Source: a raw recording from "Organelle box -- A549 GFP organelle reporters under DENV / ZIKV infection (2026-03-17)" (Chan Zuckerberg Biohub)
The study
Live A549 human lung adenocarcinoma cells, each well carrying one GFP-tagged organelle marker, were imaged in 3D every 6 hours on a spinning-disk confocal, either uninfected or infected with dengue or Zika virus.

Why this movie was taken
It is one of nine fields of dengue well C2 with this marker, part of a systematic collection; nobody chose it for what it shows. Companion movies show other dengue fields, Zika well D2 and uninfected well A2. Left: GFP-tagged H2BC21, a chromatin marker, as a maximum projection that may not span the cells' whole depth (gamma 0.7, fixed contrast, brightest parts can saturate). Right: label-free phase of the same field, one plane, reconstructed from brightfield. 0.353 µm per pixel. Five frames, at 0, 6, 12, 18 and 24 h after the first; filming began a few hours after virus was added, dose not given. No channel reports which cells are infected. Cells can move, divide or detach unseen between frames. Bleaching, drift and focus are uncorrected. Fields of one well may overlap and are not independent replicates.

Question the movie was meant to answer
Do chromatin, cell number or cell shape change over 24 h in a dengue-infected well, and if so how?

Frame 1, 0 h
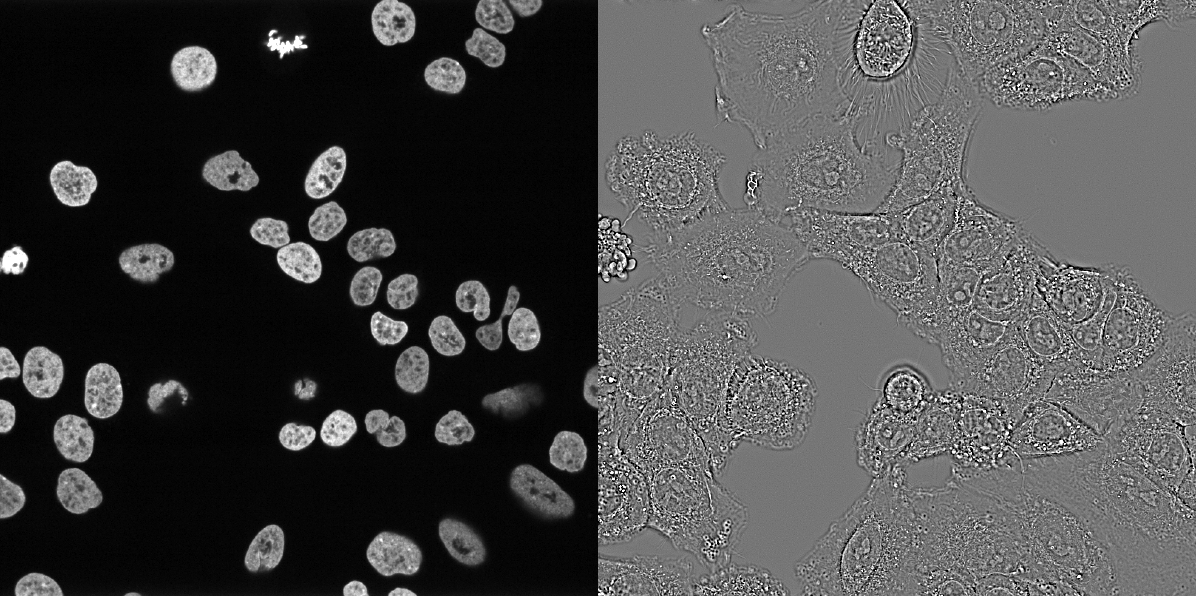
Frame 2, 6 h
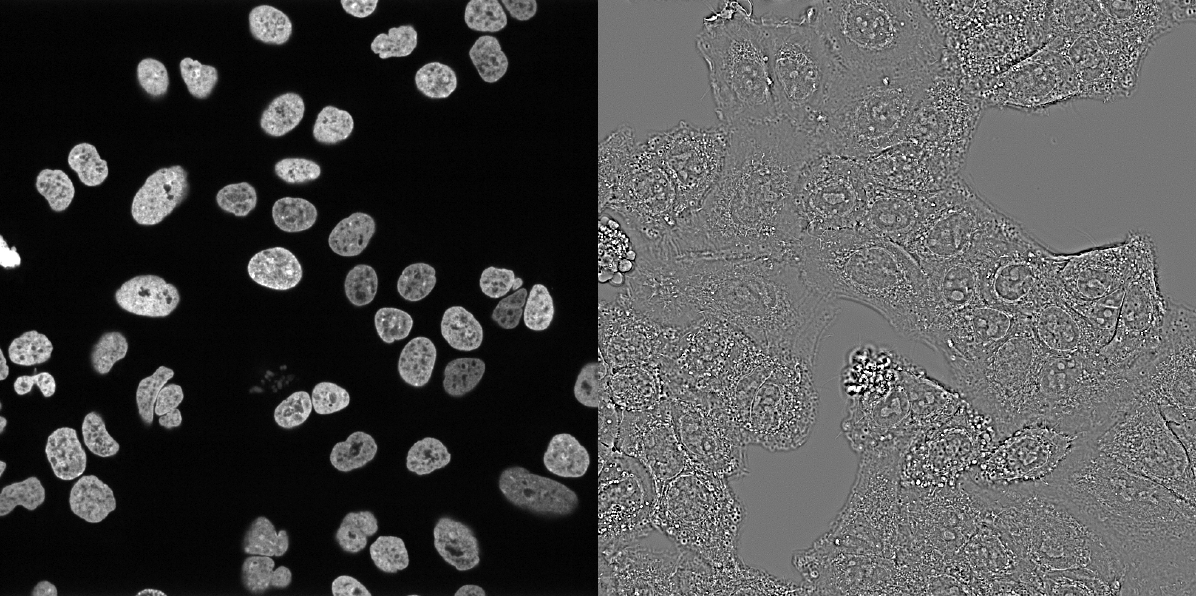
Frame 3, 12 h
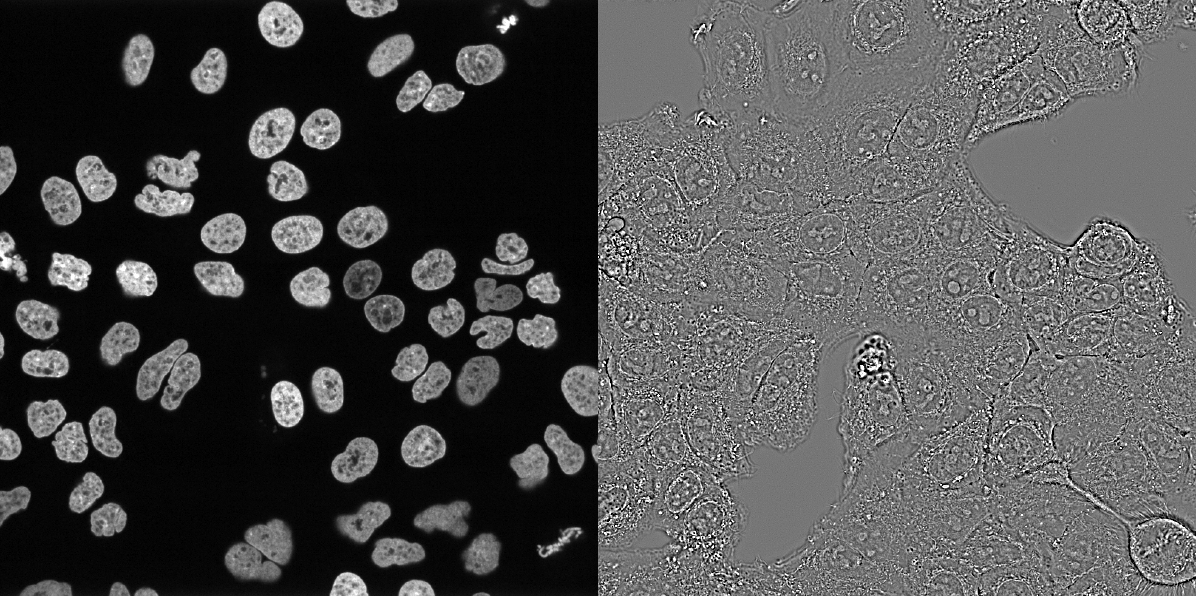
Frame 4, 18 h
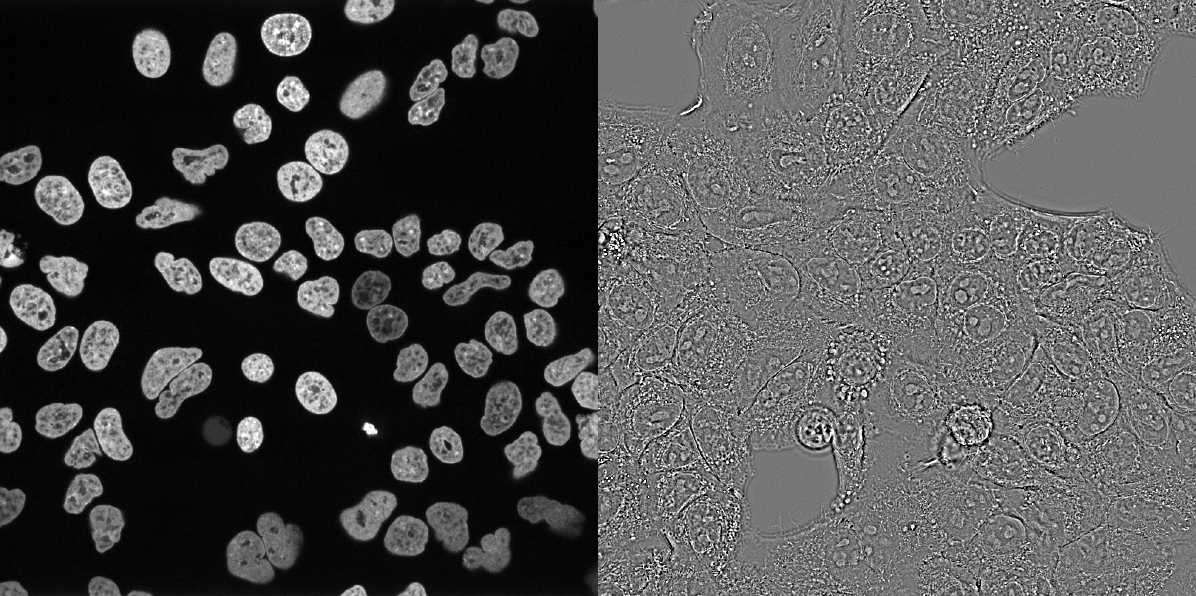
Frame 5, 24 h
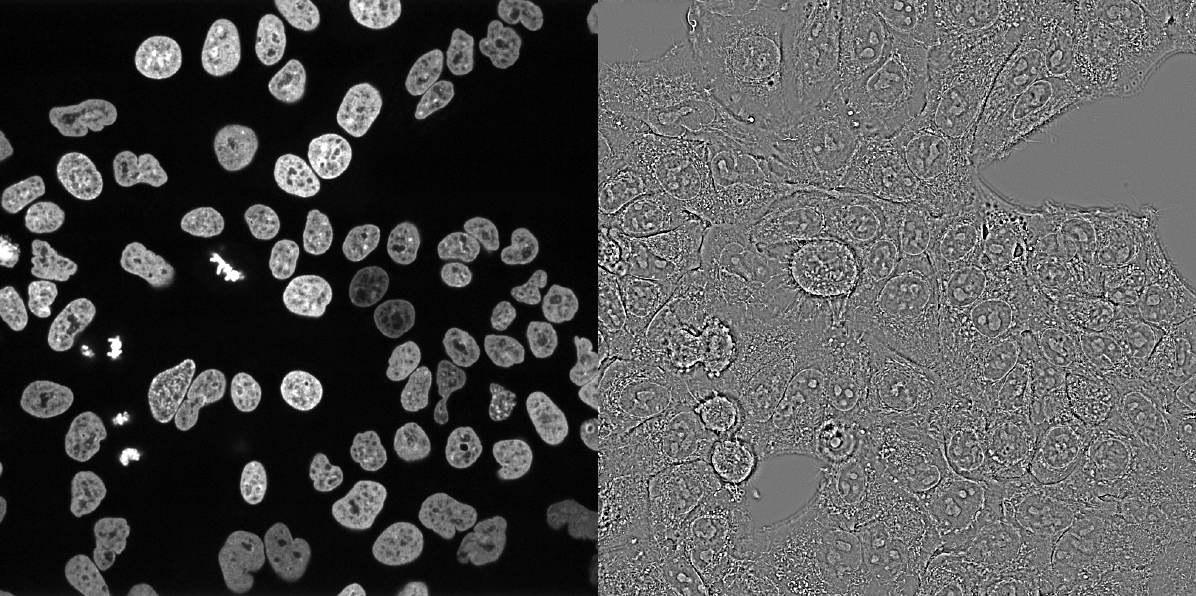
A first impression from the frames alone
Probable sister nuclei stay pressed together for 18 h, then only one turns coarsely granular, and it is not the bilobed one. Seen: from 6 h to 24 h two nuclei lie with matching contours along a narrow cleft. One keeps a pinched lower lobe throughout; the other is a crescent at 6 h and later widens. At 24 h only the wider, unlobed nucleus shows coarse bright granules and a granular rim, while the bilobed one keeps ordinary interphase texture. Established: nuclei sharing one cytoplasm usually enter mitosis together, and the granular pattern fits early prophase condensation. Inference: the two are probably separate sister cells. If the lobing records a segregation fault, the misshapen sister may be delayed, so inherited nuclear shape could predict the length of the next cycle. Alternatives are a binucleate cell with asynchronous nuclei, or stress or early death in the granular nucleus.

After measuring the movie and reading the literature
One of two pressed-together nuclei condenses first
In one dengue field two neighbouring nuclei, possibly of sister cells, lay pressed together for 18 hours and only the unlobed one looked about to divide in the last picture; one similar pair among five other movies suggests ordinary timing differences, and nothing shows that nuclear shape matters.

What cannot be tested comes first: there is no membrane or mitotic label, the division is not filmed, and no frame follows 24 h. Sisterhood, mitotic entry and delay are therefore inferences from one pair.

The sighting is real. At the edge of the left island two A549 nuclei lie face to face in 4 of 4 frames from 6 to 24 h. Both grow in parallel, from 135 to 233 and from 115 to 202 um2. At 24 h only the wider nucleus turns finely granular with a bright rim: texture variation rises from 0.23 to 0.41, while its bilobed partner stays near 0.32. Its fine texture ranks 7 of 1107 segmented nuclei in six movies. Granule density does not stand out (rank 233), and a broader score missed it (rank 237 of 1120), so the prophase reading rests on fine contrast, rim and appearance. Saturation is negligible. The projection could superpose planes, but would not readily make one adjacent nucleus granular and not the other.

Early prophase is the likeliest reading. In one Zika field a strongly granular nucleus at 0 h has two apposed nuclei in its place at 6 h. Those stay together to 24 h, when one looks granular and the other does not. That is a repeat in 1 of 5 other movies, judged mainly by eye: the nucleus scores little above its own 12 h texture, and its partner is partly blurred. Nothing ties the event to dengue, though no comparable pair was verified in uninfected cells.

A phase line fills the cleft, clearest at 12 h, but does not establish a border beyond the nuclei, and one granule ring surrounds both at 6 h. A binucleate cell remains possible (about 25%).

The proposed meaning, that inherited misshape delays a cell, is not supported. With frames 6 h apart, one nucleus in prophase and the other not fits minutes or hours of lag. The nucleus called normal was less solid than its bilobed partner at 6 and 12 h. In the Zika pair the one that condensed was the more notched at 12 h and no different in other frames. In 2 of 2 pairs the larger nucleus went first, a remark made afterwards and untested.

Timing differences between sisters are known: sister cycle times correlate at 0.73, not 1, in a tracked colon cancer line (PMC6299096), and similarity of sisters is general (PMC7018508). The record has no paper. Only the shape idea would be new; a short search found no paper on it, and this movie does not test it.

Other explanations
1. Binucleate cell with asynchronous nuclei (about 25%). For: one granule ring surrounds both nuclei at 6 h; no border resolved past the nuclei. Against: nuclei sharing cytoplasm usually condense together (established knowledge); phase line in the cleft. 2. Non-sister neighbours (about 10%). For: apposition is common. Against: similar mean reporter level at 6 h (0.429/0.450) and parallel growth. For the texture of A: 3. stress, early death or a viral effect (about 10%): no infection readout and no later frame; against, the nucleus is large and not shrunken. 4. S- or G2-phase texture (about 10%): granule density is not raised; rim and granule contrast favour prophase. For the order: 5. Lobing delays the cycle (under 5%). For: in 1 of 1 main pair the lobed nucleus was not the one condensing. Against: A was itself less solid than B at 6 and 12 h; in ZIKV_4 the nucleus that condensed was more notched at 12 h (0.911/0.949) and equal at 6, 18 and 24 h (0.942/0.939, 0.957/0.959, 0.975/0.969). 6. The larger nucleus goes first: true in 2 of 2 pairs at every measured frame, but noticed afterwards and untested.

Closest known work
Nearest, opened: PMC6299096 (passages): sister intermitotic times correlate at 0.73 (80 pairs) in a colon cancer line, so sisters are similar but not identical; same phenomenon counted in many pairs; passages read do not treat nuclear shape. PMC7018508 (opened, passages): sister cycle lengths similar across many cell types; passages read do not treat nuclear shape. PMC10338514 (opened, passages): HeLa nuclear area grows through interphase and condensation is apparent in prophase; no sister comparison in passages read. PMC9377710 (title and abstract only): bilobed nuclei in Xenopus extract; says nuclear shape influences cell cycle progression. PMC13761373 (title and abstract only): blebs usually form within 12 h of mitosis. What is left as new: only the untested idea that lobing orders sisters; a short search found no paper on it.

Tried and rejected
Whole-nucleus segmentation merged the pair and seeded watershed mis-split it; replaced by a traced cleft. A broad bright-pixel score failed the visible case (A rank 237 of 1120). The DoG score ranked the ZIKV_4 0 h nucleus first and A seventh. For ZIKV_4 at 24 h the numbers are weak: granular nucleus DoG 0.145 against 0.117 in its partner, rim 1.31 against 1.05, but its own 12 h values were 0.135 and 1.37, its CV was higher at 12 h (0.374) than at 24 h (0.331), and its bright-granule rank is 67 of 1323; the partner had the higher DoG at 6-18 h, and has a blurred edge at 24 h, so focus may exaggerate the contrast. Apposed-pair chains of >=3 frames (D2 6, D1 8, D8 12, U6 3, U4 0, Z4 4) are linked by midpoint distance only. They missed the main pair, and the one uninfected chain viewed is a cluster of several nuclei whose partners are uncertain, so they overcount and undercount; long-lived pairing in uninfected cells is not verified. Projection: a maximum projection could hide a bridge or overlap between nuclei, clip nuclei outside the slab (likely at 0 h), and superpose granules from several planes; it would not readily add granules to only one of two adjacent nuclei, but a height difference cannot be excluded. Projected GFP is not a DNA measure; the 18 h A/B rise to 1.38 could mean A was ahead, or only projection or focus.

